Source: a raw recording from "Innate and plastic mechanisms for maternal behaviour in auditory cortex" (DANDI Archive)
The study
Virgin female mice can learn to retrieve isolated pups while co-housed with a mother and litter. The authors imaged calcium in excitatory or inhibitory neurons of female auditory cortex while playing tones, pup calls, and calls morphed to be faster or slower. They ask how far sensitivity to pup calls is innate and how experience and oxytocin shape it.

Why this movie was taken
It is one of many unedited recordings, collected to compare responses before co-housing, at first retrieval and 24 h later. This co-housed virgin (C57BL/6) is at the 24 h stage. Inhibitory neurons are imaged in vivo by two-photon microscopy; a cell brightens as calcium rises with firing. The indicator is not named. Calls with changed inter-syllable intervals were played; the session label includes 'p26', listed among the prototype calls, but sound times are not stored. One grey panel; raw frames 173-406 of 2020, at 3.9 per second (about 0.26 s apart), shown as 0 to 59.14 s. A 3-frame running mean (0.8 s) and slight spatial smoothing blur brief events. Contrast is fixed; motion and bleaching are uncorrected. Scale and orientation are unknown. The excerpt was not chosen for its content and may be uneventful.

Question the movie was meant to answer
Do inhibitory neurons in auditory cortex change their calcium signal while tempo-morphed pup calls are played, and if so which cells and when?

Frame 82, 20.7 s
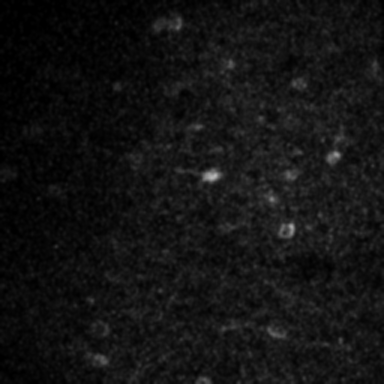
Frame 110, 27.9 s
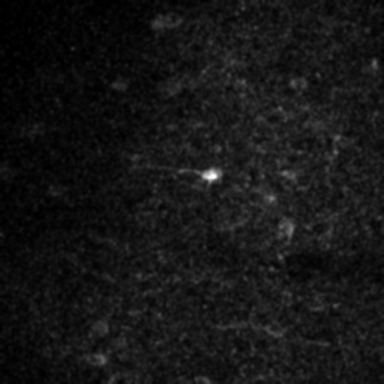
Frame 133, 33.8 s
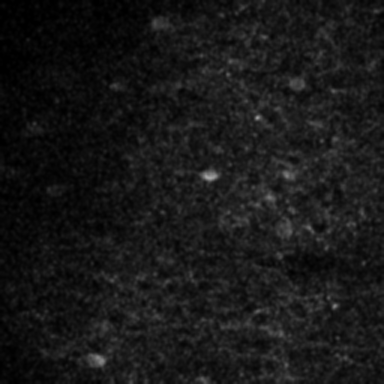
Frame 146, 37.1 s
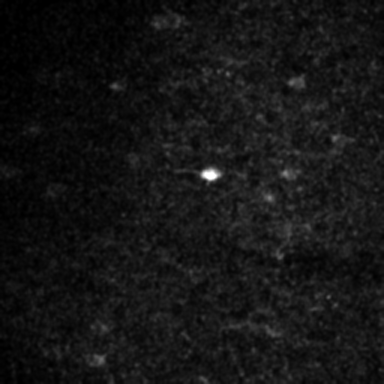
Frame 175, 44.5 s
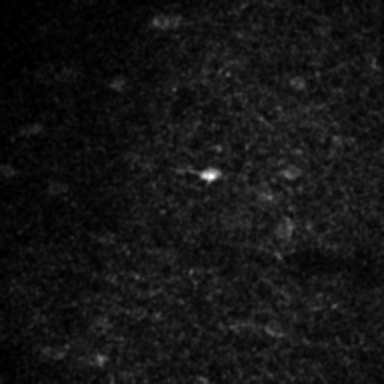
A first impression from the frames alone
One interneuron gives two fast-rise, slower-decay transients about 35 s apart, with the adjoining fibre. The rim brightens sharply around 18.4-18.9 s and fades by about 20.7 s. It does so again around 54.0-54.3 s and is largely faded by 55.6 s. The adjoining fibre brightens beside it both times. A quick rise and slower fall fits spikes followed by calcium extrusion, and brightening of the fibre would fit back-propagating spikes in its own dendrite. It is the best candidate for a sparse interneuron response, though the plane moves during both events and no sound time is known.

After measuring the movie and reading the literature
Inhibitory neuron flashes twice; its fibre only partly follows
One inhibitory neuron in a mouse's hearing cortex brightened strongly twice, 35 seconds apart, in a way that focus changes do not reproduce, but the long fibre beside it followed only partly and in a second recording lit up far more than the cell did, so it cannot be read as that neuron's own dendrite reporting its spikes.

Tests the claim needs but which cannot be run come first: sound times are not stored, and there is no electrode, movement record or depth stack. So what triggered the events, whether they were spikes, and whose fibre this is are all inferred.

What is seen: a ring-shaped labelled cell brightens strongly twice, 2 of 2 events as claimed. Linearised, registered and neuropil-subtracted, it reaches five times its baseline at 19.2 s and 2.5 times at 54.3 s, decaying with a time constant near 0.7 s. A smaller bump follows at 56.8 s.

Focus was the main worry, since the brain jolts about one pixel before each event. Frames with the most similar background, events excluded, show the soma at ordinary brightness. The same matching does predict 6 of 7 other cells, so it has some power, though the matches are moderate. One result goes the other way: close to the cell, the background of event 2 resembles event 1 more than 97% of other frames do. Soma outline and position are preserved. I judge real calcium, most simply spike bursts, 88% likely. The three-frame mean blurs the rise, so the fast-rise shape is only weakly supported.

The fibre follows in part. In event 1 the nearest 24 pixels on the left brighten with the soma, more than optical spill gives. In event 2 the increase is weak, and other neurites are crisper then. The right branch rises in 0 of 2 events. At about 7 s the left fibre doubles with a quiet soma.

A second recording of the same field, rec_15980834, argues against the simple reading, though on one episode. The left fibre reached 7.4x and the right 4.6x within a field-wide flare of neurites, the soma 1.3-1.55x. Depth-matched frames do not reproduce the fibre's brightness. The soma was not silent: its raw signal rose 2-6 sd. Another cell's process on the same line is my favoured account (60%); a dendrite acting largely on its own is a rival (25%). Back-propagation along the fibre is not shown; a share in the proximal left segment remains possible (40%).

Onsets follow jolts (chance 0.03-0.04, post hoc), but 0 of 6 jolts in the sister movie bring a rise. Movement, sound and spontaneous firing stay open.

This cell gave no comparable transient in 2 of 2 other NV28 movies, while other cells did in 5 of 5 movies. Soma-weighted and local dendritic events in interneurons are published (PMC9640570). The source paper could not be opened. Nothing here is established as new; the useful correction is not to assign this fibre to this soma without a depth stack.

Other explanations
1. Focus or motion makes the soma events, about 10%. For: a jolt of about 1 px before both events; event 2's local background resembles event 1's. Against: matched non-event frames stay dim, with a positive control; preserved outline; jolts at frames 82 and 231 bring 1.32x (during decay) and 1.08x (clip end) only.
2. Movement- or arousal-linked firing, about 30%. For: 2 of 2 onsets, and the third bump, follow a jolt; circular-shift fraction 0.03-0.04, post hoc. Against: 3 of 5 large jolts in this clip are followed by a rise and 0 of 6 in rec_15980834. No movement record.
3. Response to a pup call, about 30%: untestable, no sound times.
4. Spontaneous firing, about 30%: cannot be told from 2 and 3.
5. Back-propagation into the proximal left process, about 40%. For: coupled in event 1 within 24 px, beyond spill. Against: weak in event 2, absent in the right branch (0 of 2), fibre brightest when the soma is not.
6. Plane tilt or field-wide neurite activity explains the fibre in event 2, about 45%. For: neurite contrast elsewhere is z 2.0-2.3 at frames 213-216. Against: z 0.7 or less in event 1.

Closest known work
Nearest opened: PMC9640570 (passages), hippocampal PV interneurons in awake mice. Same: events largest at the soma and falling along the dendrite (putative back-propagation), and separate local dendritic events. Differs: hippocampus, traced dendrites, field potential. Left as new here: nothing established; one untyped cell in auditory cortex with unresolved fibre ownership.
PMC6664352 (opened, passages): review; somatic calcium tracks firing in cortical GABAergic neurons. Differs: calibrated with electrodes.
PMC4460767 (opened, passages): VIP cells in A1 fire spontaneously at 0.85 Hz on average and are driven by sensory input. Differs: electrical recording.
PMC8058405 (opened, passages): running raises spontaneous firing in auditory cortex. Differs: probes, running measured.
PMC6226614 (opened, passages): GCaMP6s in auditory-cortex NDNF interneurons with sound. Differs: known type and sound times.
PMC8387235 (opened, passages): same laboratory and co-housing; photometry rather than single inhibitory cells.
PMC7677212 (source) and PMC2278771 (bitufted interneuron back-propagation): not open; leads only.

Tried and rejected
Focus as the cause of the soma events: matched frames (events excluded) and a positive control speak against it; not excluded absolutely, matches are moderate. An earlier local match was contaminated because event 2 frames were among the matches for event 1; it was redone. Saturation, spliced or repeated frames: rejected. Population-wide response: 0 of 12 cells shared both events. Optical spill along the fibre: rejected for event 1, marginal for event 2. Jolt-locking: suggestive here, 0 of 6 in rec_15980834. Averaging and excerpting: a 3-frame mean cannot make a tenfold-frame event or a fourfold rise but blurs onset; the excerpt is 232 of 2020 frames, so event rate and 'sparse' cannot be judged. Single plane: overlap in depth could join the fibre to the soma falsely. First registration script failed and was rerun.

